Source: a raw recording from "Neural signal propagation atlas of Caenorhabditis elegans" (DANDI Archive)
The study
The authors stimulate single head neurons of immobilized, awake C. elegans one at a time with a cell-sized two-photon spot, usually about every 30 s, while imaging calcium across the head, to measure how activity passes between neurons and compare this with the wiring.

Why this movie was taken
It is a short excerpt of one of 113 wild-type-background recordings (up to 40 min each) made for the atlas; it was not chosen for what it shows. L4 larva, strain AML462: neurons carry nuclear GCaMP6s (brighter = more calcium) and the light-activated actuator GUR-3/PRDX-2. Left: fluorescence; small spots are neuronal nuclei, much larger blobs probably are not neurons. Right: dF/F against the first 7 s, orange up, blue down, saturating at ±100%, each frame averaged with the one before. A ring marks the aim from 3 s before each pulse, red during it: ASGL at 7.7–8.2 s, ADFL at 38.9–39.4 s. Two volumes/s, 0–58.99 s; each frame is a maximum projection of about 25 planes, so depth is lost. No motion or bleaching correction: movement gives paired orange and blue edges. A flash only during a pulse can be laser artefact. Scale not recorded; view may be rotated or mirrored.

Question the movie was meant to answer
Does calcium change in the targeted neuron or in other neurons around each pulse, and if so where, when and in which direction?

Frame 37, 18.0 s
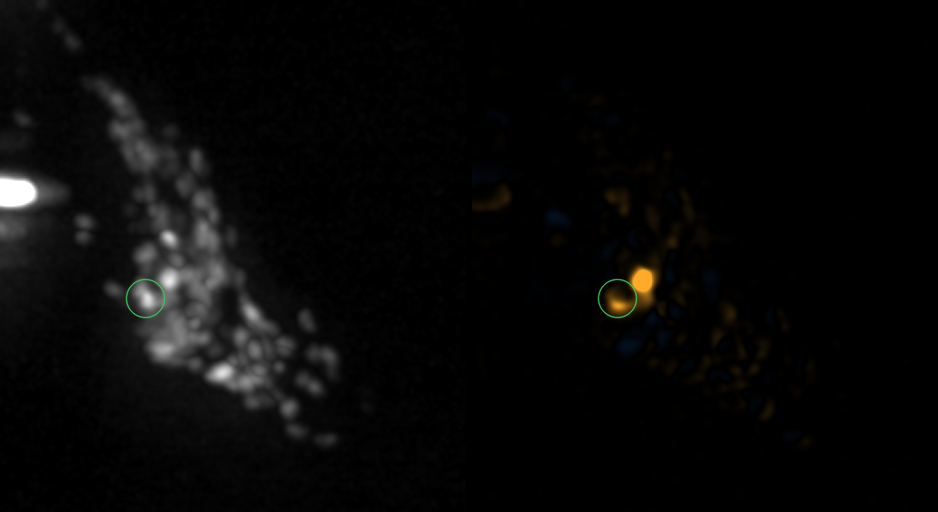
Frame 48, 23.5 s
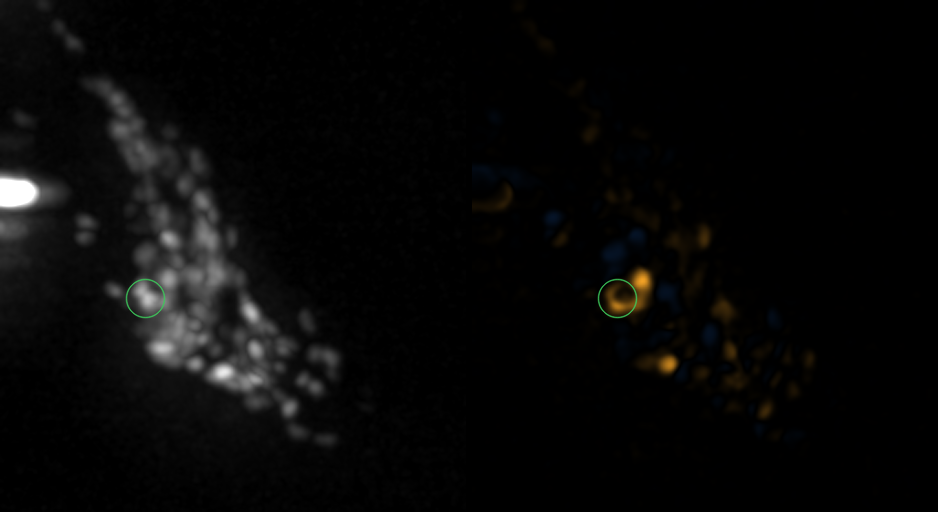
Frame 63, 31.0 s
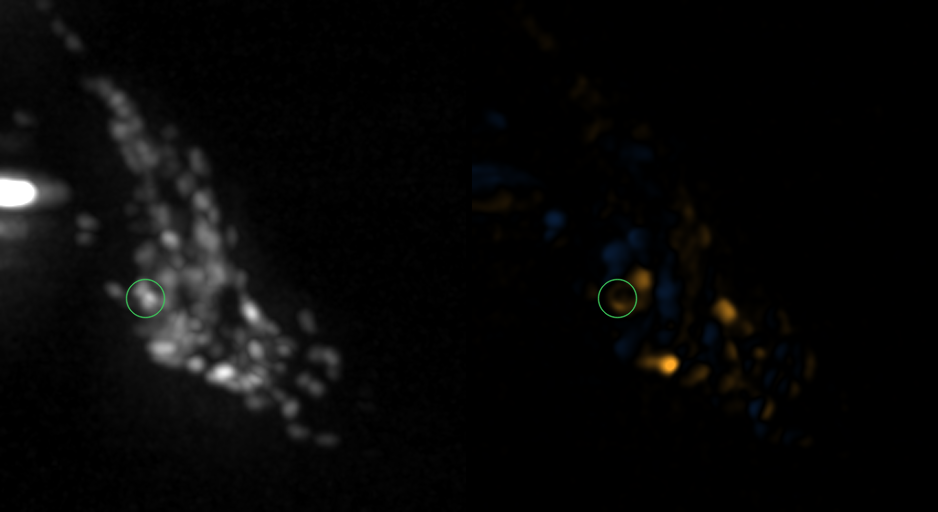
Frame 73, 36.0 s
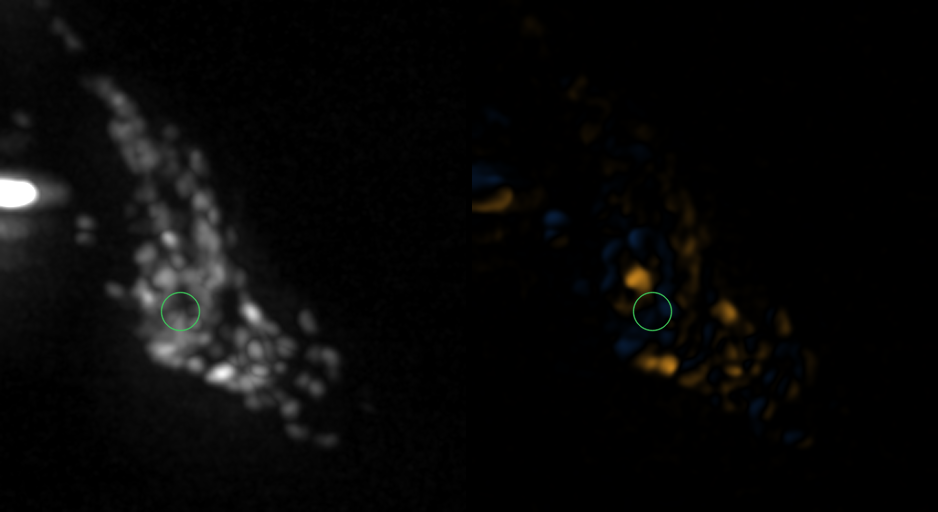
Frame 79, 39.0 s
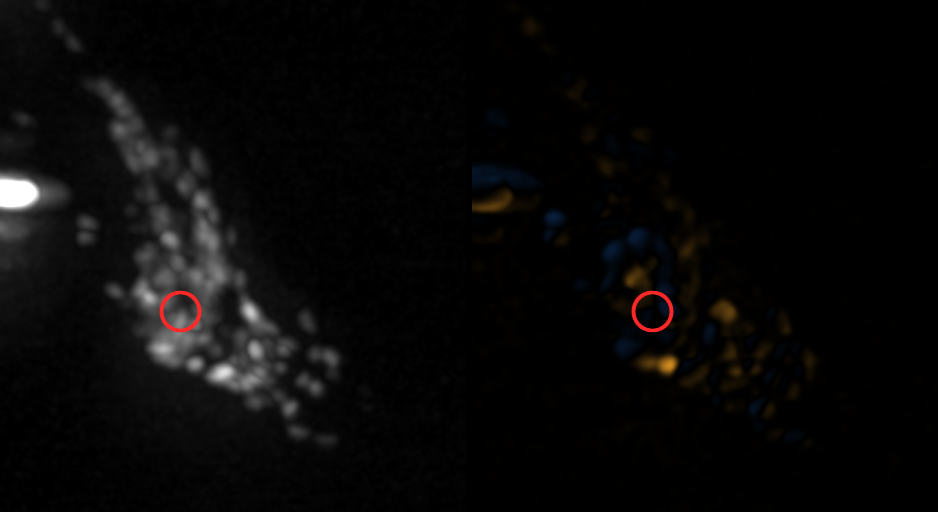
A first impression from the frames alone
The fast responder to the ADFL pulse may already have been weakly active after the ASGL pulse. Seen: from about 11.5 s to roughly 28 s a weak shoulder hangs on the ADFL-ward side of ASGL's neighbour. Judged by eye from the two aims in the close-ups, it lies almost exactly where the fast nucleus brightens from 41.0 s. The notes left the shoulder as a possible third neuron or blur and never linked it to this cell. Inference: one neuron may have responded weakly to the ASGL pulse and strongly to the ADFL pulse. If it is ADFL, the first episode would be a candidate ASGL-to-ADFL influence, direct or indirect. If it is not ADFL, it could be a shared downstream cell, or a bystander whose stray-light dose depends on its distance from the aim, since it lies closer to ADFL's aim. Optical spread from the bright neighbour is also possible.

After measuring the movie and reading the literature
Early glow beside ASGL is probably another spot
After the first laser pulse there really is a weak extra glow near the cell that later answers the second pulse, but it is centred about 5 pixels away, on a dim spot, so most of it does not come from that cell, although a very small early response of the cell cannot be ruled out in this flattened view.

The decisive tests could not be run: depth was discarded, names of individual spots are not in the movie, there is one ASGL pulse, and none of 5 other movies aims at these cells. What follows is what one flattened recording allows.

The question is whether the cell that lights quickly after the ADFL pulse had already answered the ASGL pulse. The early glow is real in this one event. At the fast cell's place, fluorescence rises 29-39 counts between 11.5 and 22.5 s, against a single-frame SD of 3.3, then fades. Drift would act in the opposite direction. Spread estimated in the first seconds accounts for about half.

But the glow is not centred on that cell. Fitted centres lie near x=166-169 in 4 of 4 windows, and the cell at 173.4. A nucleus answering more weakly should dim evenly. Instead the early response falls from 0.84 to 0.14 of the later one across the nucleus (frames 35-46). The gradient is present in 22 of 22 overlapping frame pairs after the ASGL pulse and in 0 of 13 while the same cell is genuinely dim, late in its own decay. Fitted together, a spot at (167,300.5) takes 37-52 counts and the fast cell 0-13; extra fast-cell signal injected into the real image is recovered correctly.

Some measurements cut the other way. The fast-cell term is above zero in 3 of 4 windows, about 6-9% of its later response, so a weak early response remains possible. The plain-image peak in frames 103-108, when the fast cell is dim, also moves toward the spot, so peak position alone is weak evidence. The pre-pulse bump is poorly localised, and my first injection test failed at low strength.

The projection could have produced the apparent link: it stacks cells from different depths, and blur from two bright cells shows most in a dark gap. Smoothing and two-frame averaging in the displayed change map widen this further; I measured the left panel. A separate dim nucleus is my preferred reading, but its identity, its own calcium change and any cause are untested. The fast cell is not securely ADFL either.

The nearest paper opened is the source, PMC10632145, which reports that most close neighbours of a target do not respond and that ADF is hard to segment. Nothing firm is left as new.

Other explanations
(1) Only optical spread or defocus from ASGL and the neighbour: 0.25. For: their traces explain 76% of the shoulder's variance, correlations at x=174-176 are up to 0.85, and they decay together. Against: spread is strongly one-sided and early coefficients predict only about half. Irregular defocus in a dark gap is not excluded. 
(2) The fast nucleus is the main source of the shoulder (the reader's link): 0.03. Against: centre, ratio gradient, positive control. 
(3) The fast nucleus contributes weakly beside the spot: about 0.12 (may coexist with either main reading). For: joint fit 9-13 counts in 3 of 4 windows. Against: 0 in the fourth, and the amount depends on the shape assumed for spot and blur. 
(4) Drift or ring overlay: under 0.03; drift has the opposite sign and drawing the ring before the pulse does not move the trace. 
Signalling, stray light and coincidence cannot be separated on one pulse. The fast nucleus is not securely ADFL: it is about 10 px from the aim and another nucleus at (183,320), similarly far, brightens later.

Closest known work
PMC10632145 (opened, passages): nearest; same dataset, and says most close neighbours do not respond and ADF is hard to segment. It does not discuss this event in the passages read. What is left as new: only a possible 6-9% contribution, which is not established. 
PMC11228852 (opened, passages): same strain type and stimulation; example is AIYL to AIM; no ASG or ADF hit. 
PMC4894571 (not opened, abstract): dense worm head nuclei are hard to separate; Gaussian mixtures help. 
PMC7054665 (not opened, abstract): ASG responds to warming and affects AIN and AVJ; different stimulus.

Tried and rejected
Earlier injection on a mirrored background worked only at 35 and 50 counts; at 0 and 15 it returned a false spot of about 24 counts at (161,312), and at 25 it returned x=167.6,y=308.5. The mirrored background is therefore unreliable and I no longer rest on it; a check injects into the real image instead. 
Fast-shape-only fits gave 22-39 counts, which looked like support, but the free spot fitted better in 4 of 4 windows and so did the fixed spot. 
Plain-image Laplacian peak dropped as a separator (see frames 103-108). 
Late-frame ratio profiles depend on the baseline: against frames 70-78 they slope the other way (0.03 to 0.34, frames 103-108); against the pre-pulse baseline they are flat (0.36-0.45, frames 101-106). 
Lag regression: 0.5 s lag improves rms only from 6.28 to 5.89; not decisive. 
Other movies' aim traces: not used, baseline SD up to 0.62 from motion and overlay.

